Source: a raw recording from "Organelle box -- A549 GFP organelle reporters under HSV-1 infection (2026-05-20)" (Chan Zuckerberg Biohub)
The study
Live A549 human lung adenocarcinoma cells, each well carrying one GFP-tagged organelle marker, are left uninfected or infected with mCherry-tagged herpes simplex virus 1 (HSV-1) at MOI 3 and imaged on a spinning-disk confocal. The collection pairs organelle reporters with label-free phase, virus and DNA signals.

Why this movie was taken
It is one field of the uninfected control, well A3, a comparison for infected fields in well B3 with the same marker and fixed contrast. Top left: GFP-tagged LAMP1 (lysosome marker), a maximum projection that may not span the cells' whole depth. Top right: phase reconstructed from brightfield, one plane. Bottom left: the virus's mCherry channel, one plane; no virus was added to this well. Bottom right: Hoechst (DNA), one plane. Eight frames, 3 h apart, 0 to 21 h after virus was added to the infected wells; 0.349 µm per pixel. Cells can move, divide or detach unseen between frames. Fluorescence is reduced in size with gamma 0.7; the brightest parts can saturate. Bleaching, drift and focus are uncorrected. Fields of one well may overlap and are not independent replicates.

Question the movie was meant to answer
Without infection, do the LAMP1 signal, cell layer and nuclei change over 21 h, and how, and is there any signal in the mCherry channel?

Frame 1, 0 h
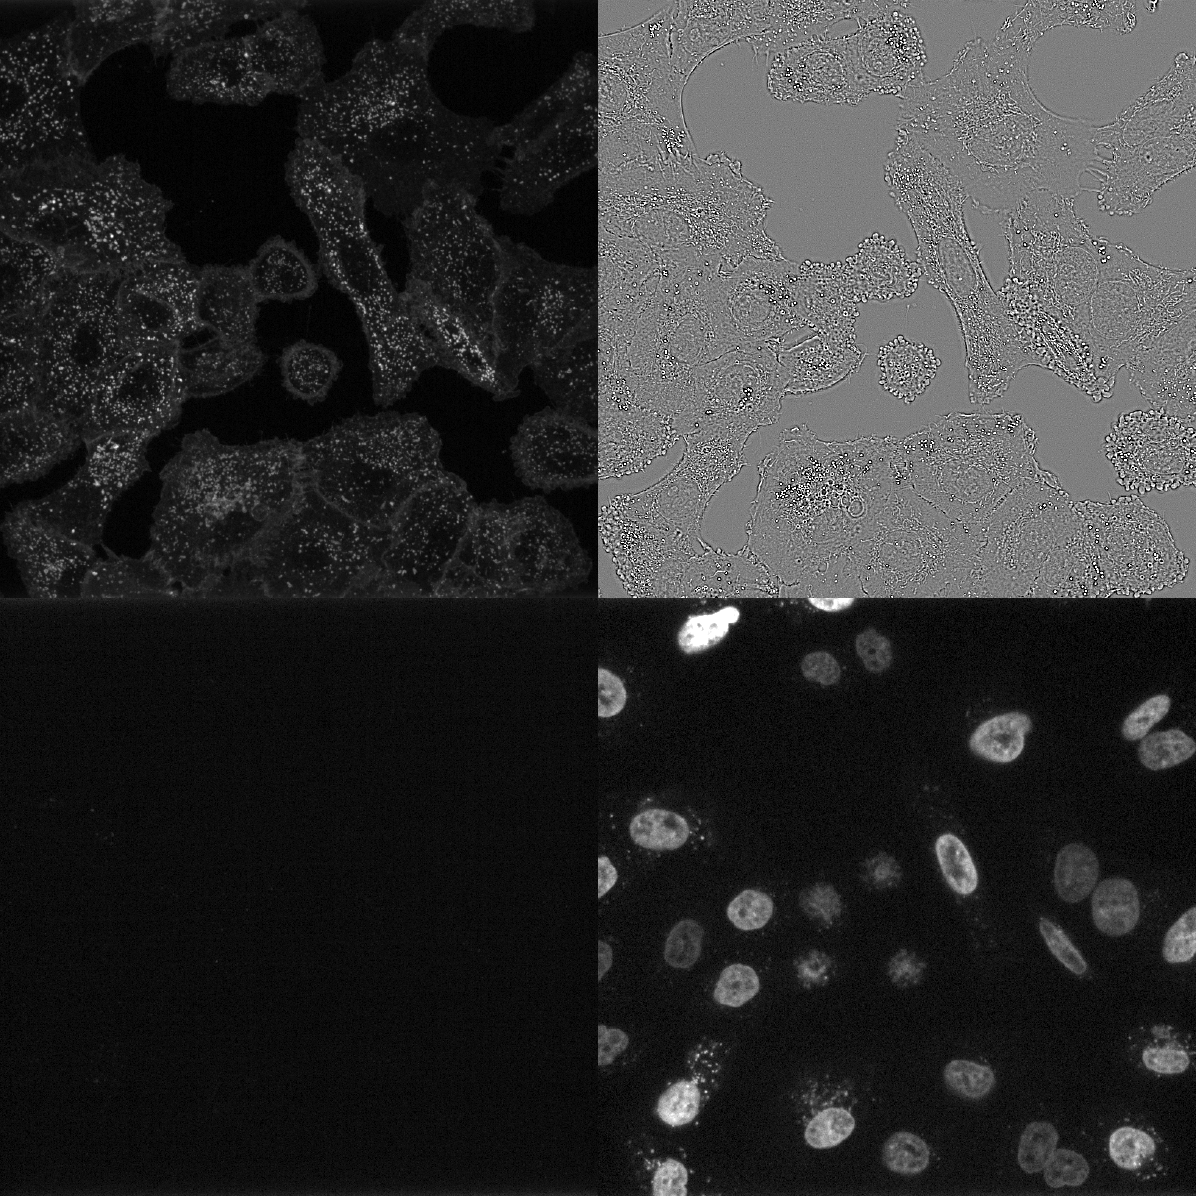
These are A549 cells, an epithelial line from human lung adenocarcinoma, and their lysosomes are marked by LAMP1-GFP. LAMP1 is a heavily glycosylated protein of the lysosomal and late endosomal membrane. Lysosomes break down endocytosed and autophagic cargo and are carried along microtubules between the perinuclear region and the periphery. This uninfected well tests how far lysosomes, cell layer and nuclei change with time alone, before differences in infected wells are credited to HSV-1.

At the start the cells form spread, cohesive islands separated by bare substrate, about a quarter of the field, so they have room to migrate and divide. LAMP1 marks roughly a hundred resolved puncta per cell on average, dispersed in most and clustered beside the nucleus in some. A fainter haze reaching the cell edges is probably reporter at the plasma membrane or in transit.

Most nuclei are smooth interphase ovals with dark areas, probably nucleoli. Four small, ragged, dim ones lie in compact cells with knobbly margins; these may be recently divided daughters still respreading, or nuclei partly outside the Hoechst plane. Several cells also have Hoechst puncta that coincide with LAMP1 puncta, suggesting dye held in lysosomes.

The mCherry channel is nearly empty; its few faint specks overlie cells and are more likely autofluorescence than virus.

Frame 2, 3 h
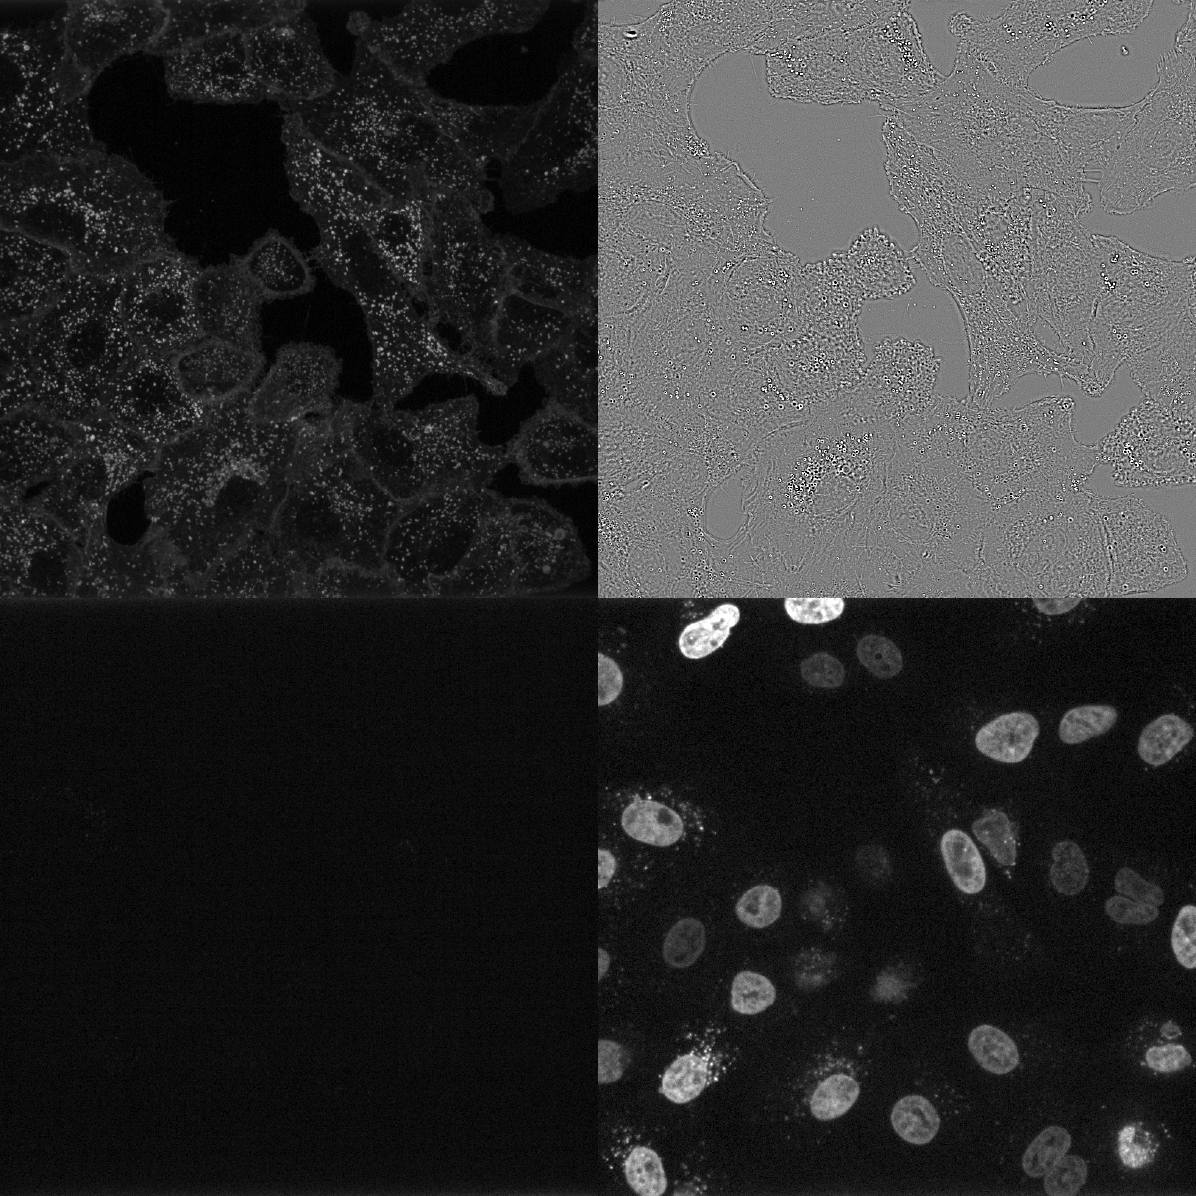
The A549 cells are spreading over bare substrate and joining their neighbours, probably by extending actin-driven lamellipodia, and bare substrate falls from about a quarter to a sixth of the field. The isolated compact cell in the central gap has flattened onto the lower island, and the left and lower islands now meet. Division has probably begun too: in the right-hand island one large, dim nucleus has given way to two smaller ones side by side, with a LAMP1-visible border running between their cells. Knobbly margins have smoothed on several cells, which suggests recovery from plating or handling.

LAMP1 remains in discrete puncta, with dispersed and perinuclear arrangements both persisting. An elongated, lysosome-rich cell has probably moved its nucleus some 45 µm along its neighbour, trailing a thin tail, and its lysosomes have travelled with it.

The compact cells' nuclei are still dim after 3 h, and one is now smoother, so I now favour nuclei partly outside the Hoechst plane over newborn daughters. Perinuclear Hoechst puncta are more numerous, perhaps from continued dye trapping in lysosomes or a focus shift. One lower nucleus has become irregular and speckled while its cell stays spread; it may be entering mitosis or deteriorating. Beside a right-edge nucleus lies a small, separate DNA body, already faint at 0 h, perhaps a micronucleus. The mCherry channel still shows only faint specks.

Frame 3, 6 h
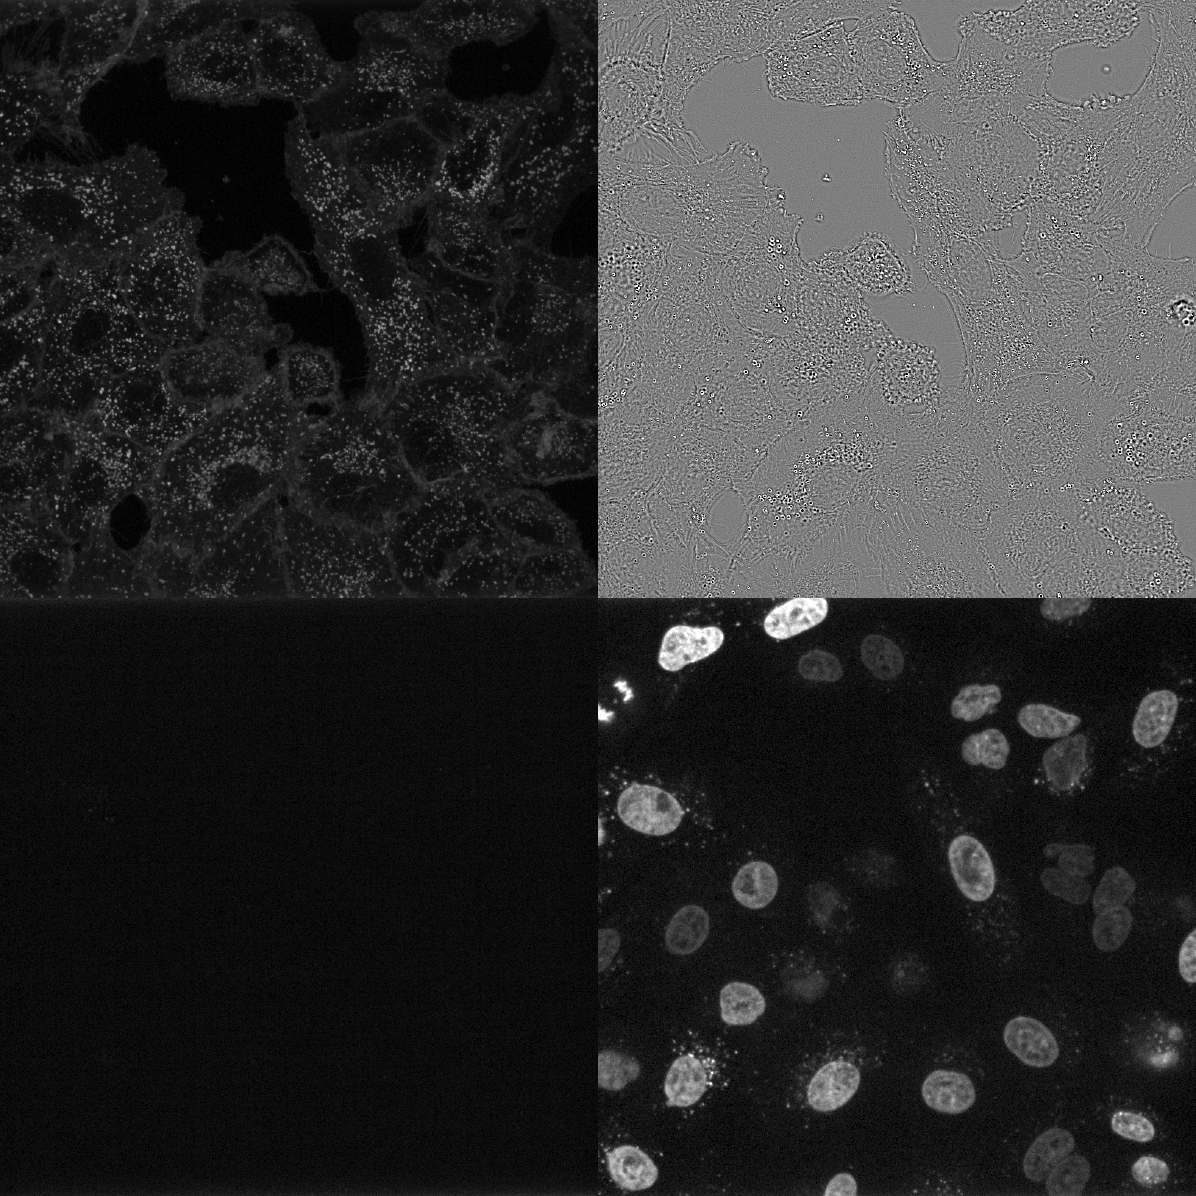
The cell layer keeps growing by division as well as spreading. At the left edge, a nucleus that was in interphase at 3 h has probably given way to two very bright, ragged chromatin masses about 10 µm apart, inside a rounded cell with fine peripheral fibres. This fits mitosis, perhaps anaphase, though fragmentation in a dying cell cannot be excluded. In the upper part of the right-hand island, two smaller, similarly bright nuclei lie where one large nucleus was, so that cell probably divided between frames. Farther down the same island, another dim nucleus has been replaced by two, beside the pair already there, probably a further division.

The irregular, speckled lower-right nucleus has also been replaced by two small nuclei in a compact, knobbly area, so it was probably entering mitosis rather than deteriorating.

Cells have also closed the cleft above the lower island and narrowed the upper-right gap, while the large central gap and an opening at the lower-right corner persist. LAMP1 stays punctate, with lysosomes moving along with their cells rather than collapsing or dispersing. The mCherry channel remains nearly empty.

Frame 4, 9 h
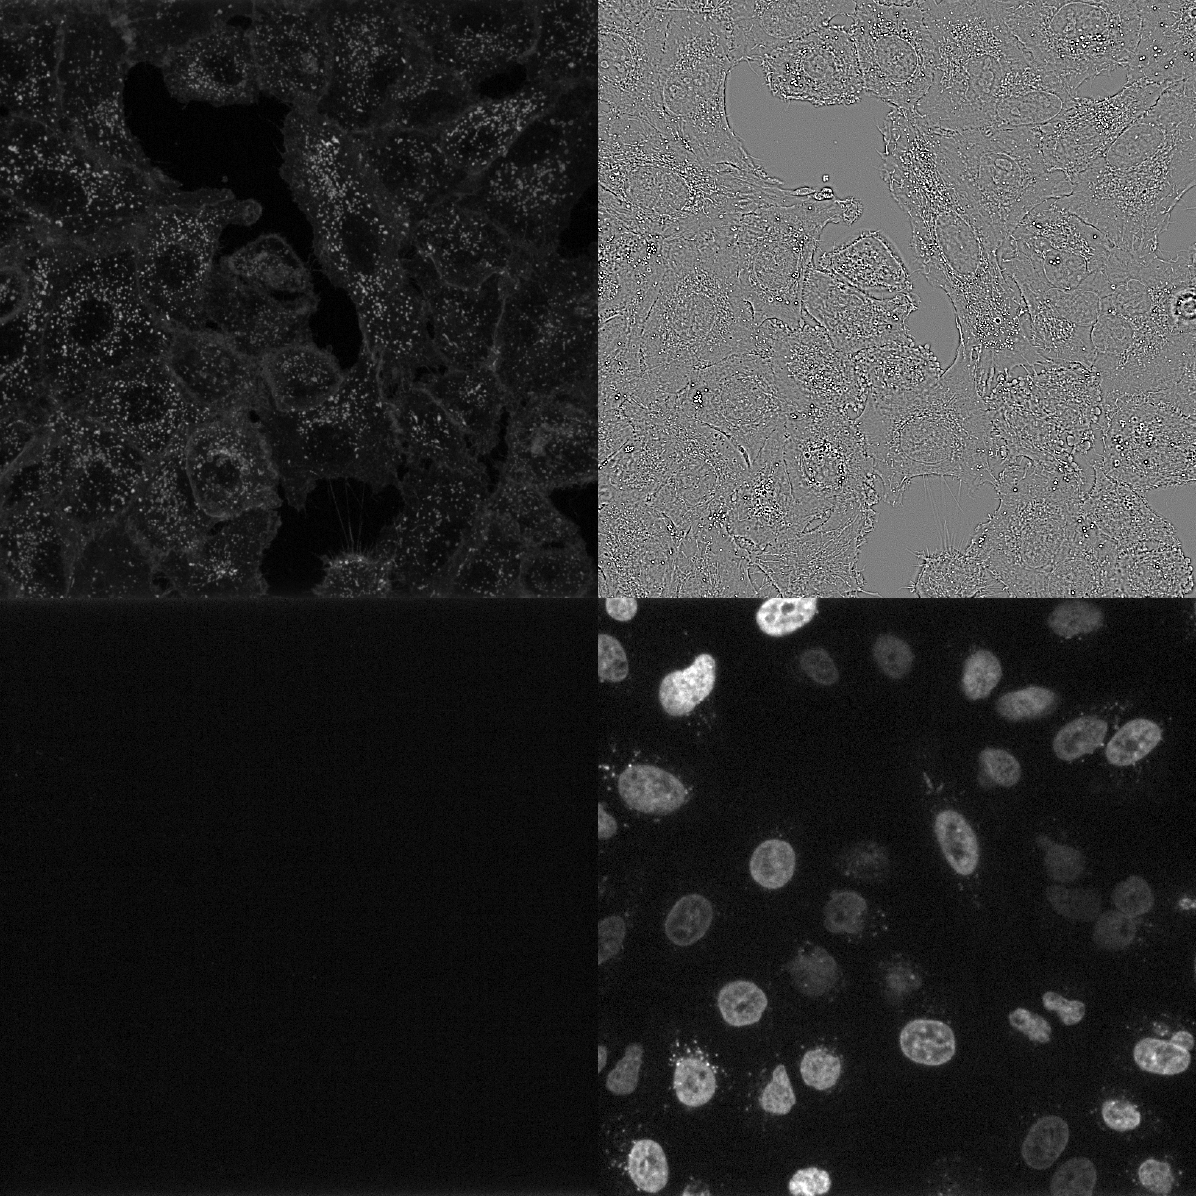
The uninfected layer is still dividing, but it is also remodelling its contacts, so local coverage is not simply rising. The bright chromatin masses at the left edge have been replaced by two smooth nuclei with interphase texture, which supports mitosis over fragmentation. In two other lower cells, single nuclei have given way to pairs of small, irregular ones, probably new divisions; the rightmost pair lies in compact, knobbly cells that appear not to have respread fully.

Cells have almost sealed the upper-right gap and narrowed the central one. At the bottom, however, they have parted around a new gap crossed by fine LAMP1-visible strands. These are probably retraction fibres left by a withdrawing cell, pointing to migration or contraction rather than cell loss. At the right edge, by contrast, a small rounded body in phase now shows a compact Hoechst core only about 4 µm across. It may be a dead cell or fragment lying on the layer, although the field edge cuts it and its origin is unseen.

Two dim central nuclei are clearer, consistent with their cells flattening or shifting into the Hoechst plane. Lysosomes remain discrete and variably dispersed, including through these shape changes. The mCherry channel shows no convincing signal.

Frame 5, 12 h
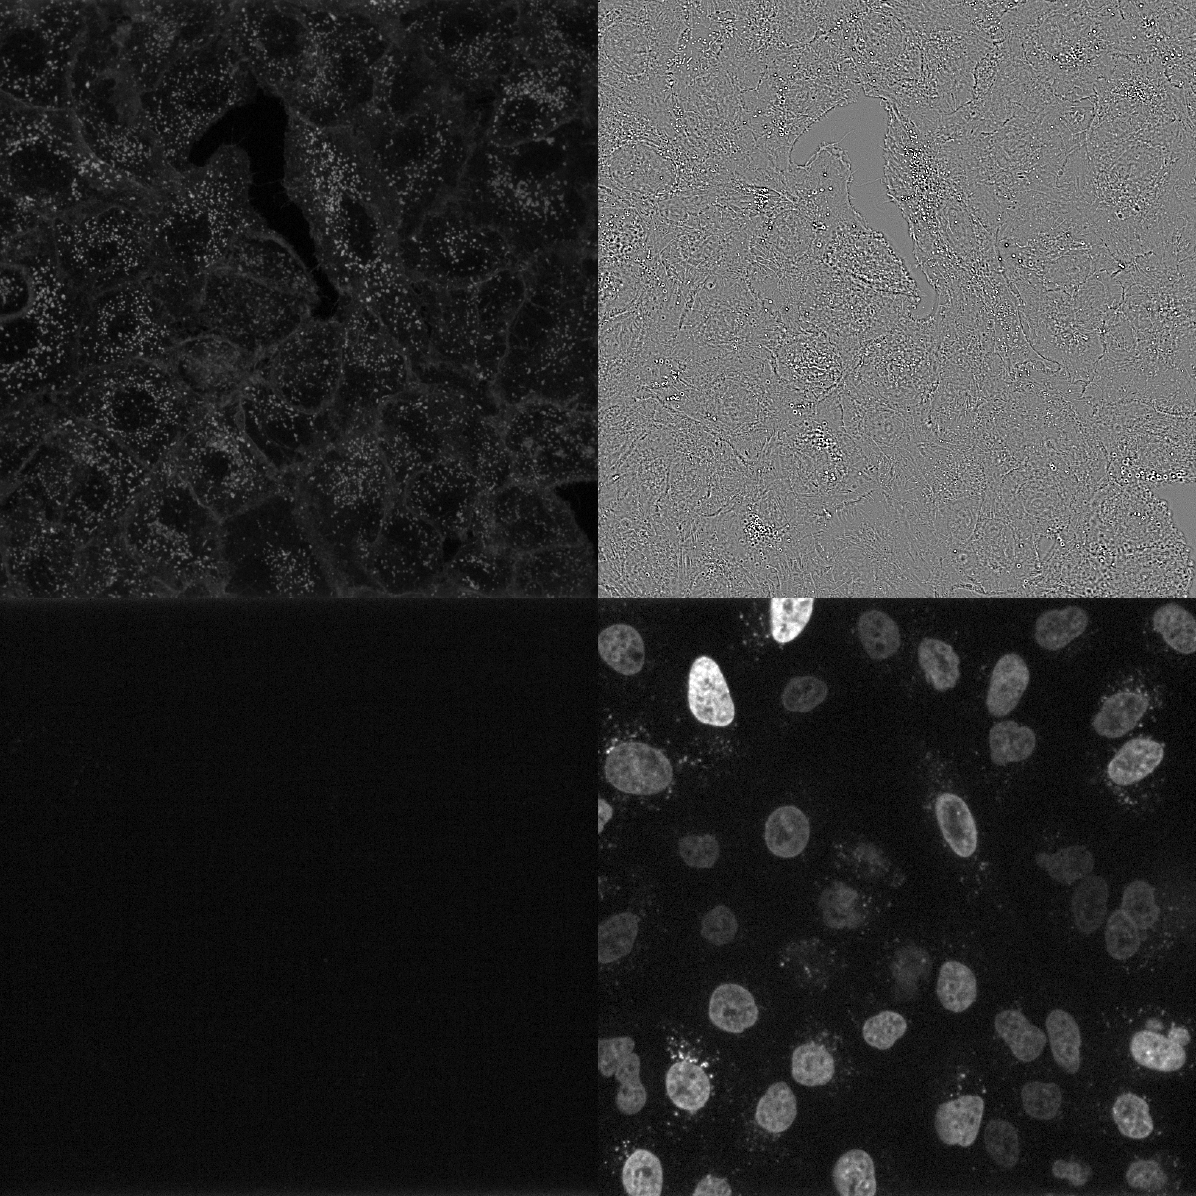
The uninfected A549 cells are approaching a confluent sheet, through both spreading and division. They have closed the bottom gap and reduced the central one to a narrow cleft. A nucleus with nearby Hoechst puncta now lies where the retraction fibres ran, so the withdrawn cell probably respread, perhaps along those adhesions. That would make the 9 h opening a temporary retraction.

Below the cleft, a large nucleus has given way to two smaller ones, as has another in the left-hand island, so two more cells probably divided unseen. The rightmost pair from 9 h has enlarged and smoothed, consistent with daughters entering interphase and respreading.

Two central nuclei remain dim, one reduced to faint haze and puncta. This weakens my 9 h suggestion that those cells were flattening; they may be thick or lie partly over neighbours.

Lysosomes keep their punctate, variably perinuclear distribution as the cells crowd together, and mCherry remains essentially absent.

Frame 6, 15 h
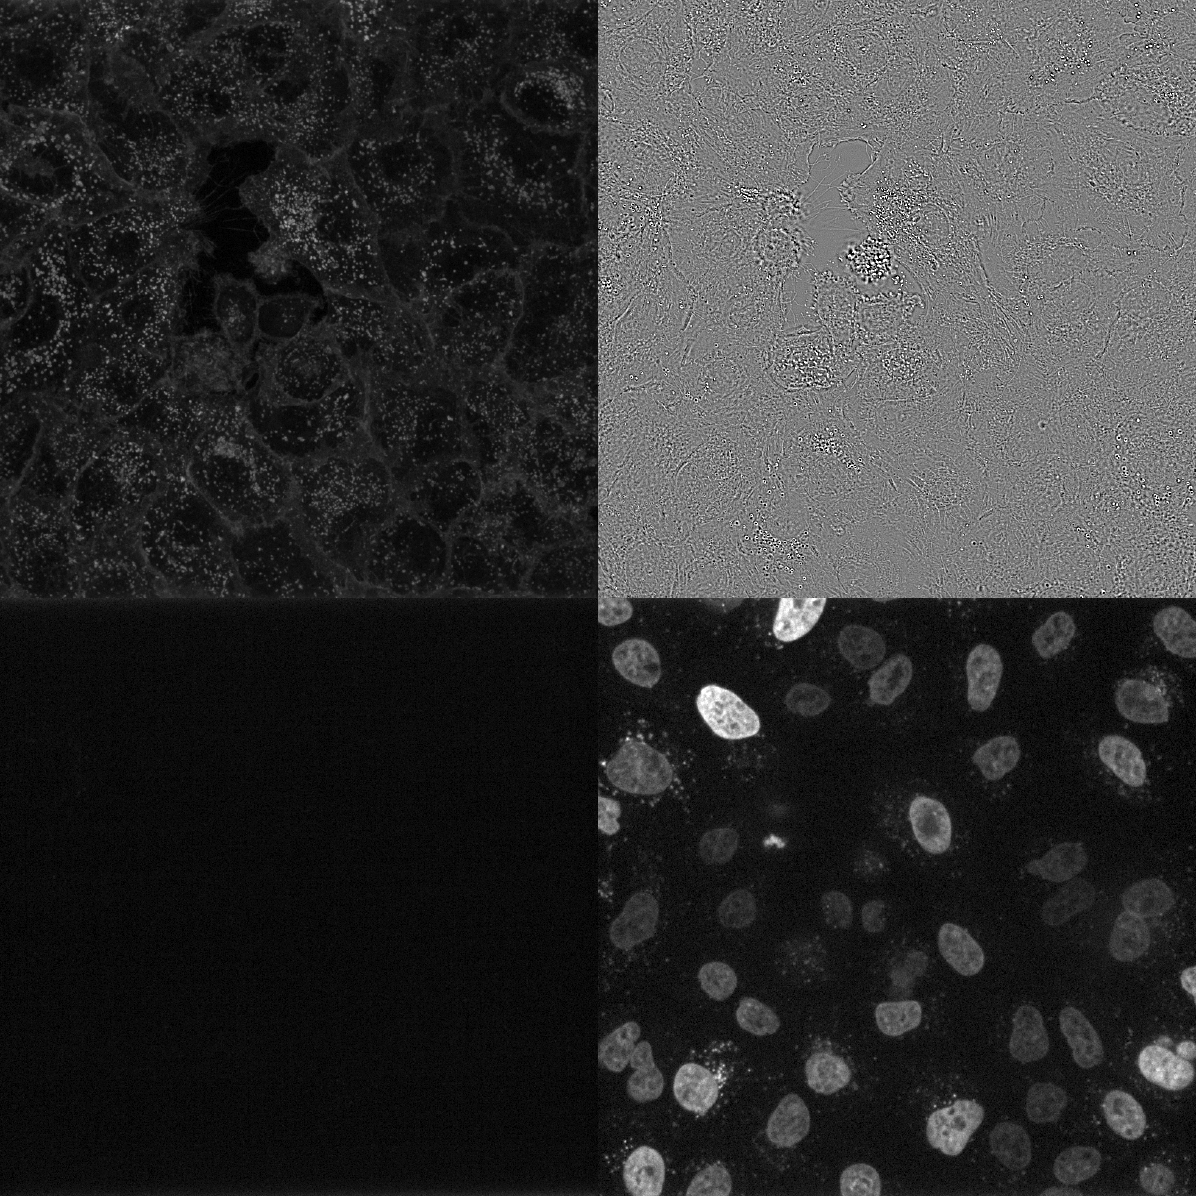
Division has probably reshaped the central gap while cells keep sealing the layer elsewhere: its upper end has closed, but it has opened lower down, so its area is unchanged at about 900 µm². On the gap's left margin, the cell with a smooth nucleus at 12 h is now two adjoining rounded bodies in phase. The lower holds compact, bright chromatin and the upper a blurred Hoechst patch, probably chromatin outside the imaged plane. Fine LAMP1-visible strands cross the adjacent bare substrate, consistent with retraction fibres anchoring a cell in anaphase or telophase. Pyknosis remains possible, so the next nuclei matter. In other cells, daughters respread along such fibres to reoccupy the mother's footprint [PMC7614879].

In the lower-left layer, one large nucleus has given way to two smaller ones, probably another division. Below the gap, two small nuclei in separate compact outlines replace one dim nucleus, suggesting that this poorly resolved cell was alive and divided.

Beside them, a granular cell on the gap's margin has contracted into a dense, beaded mass with only Hoechst haze and puncta visible in this plane; its withdrawal also helps open the gap. It may be rounding, stressed or dying. The lower-right opening has almost closed. Elsewhere lysosomes remain discrete and variably distributed, and mCherry shows no convincing signal.

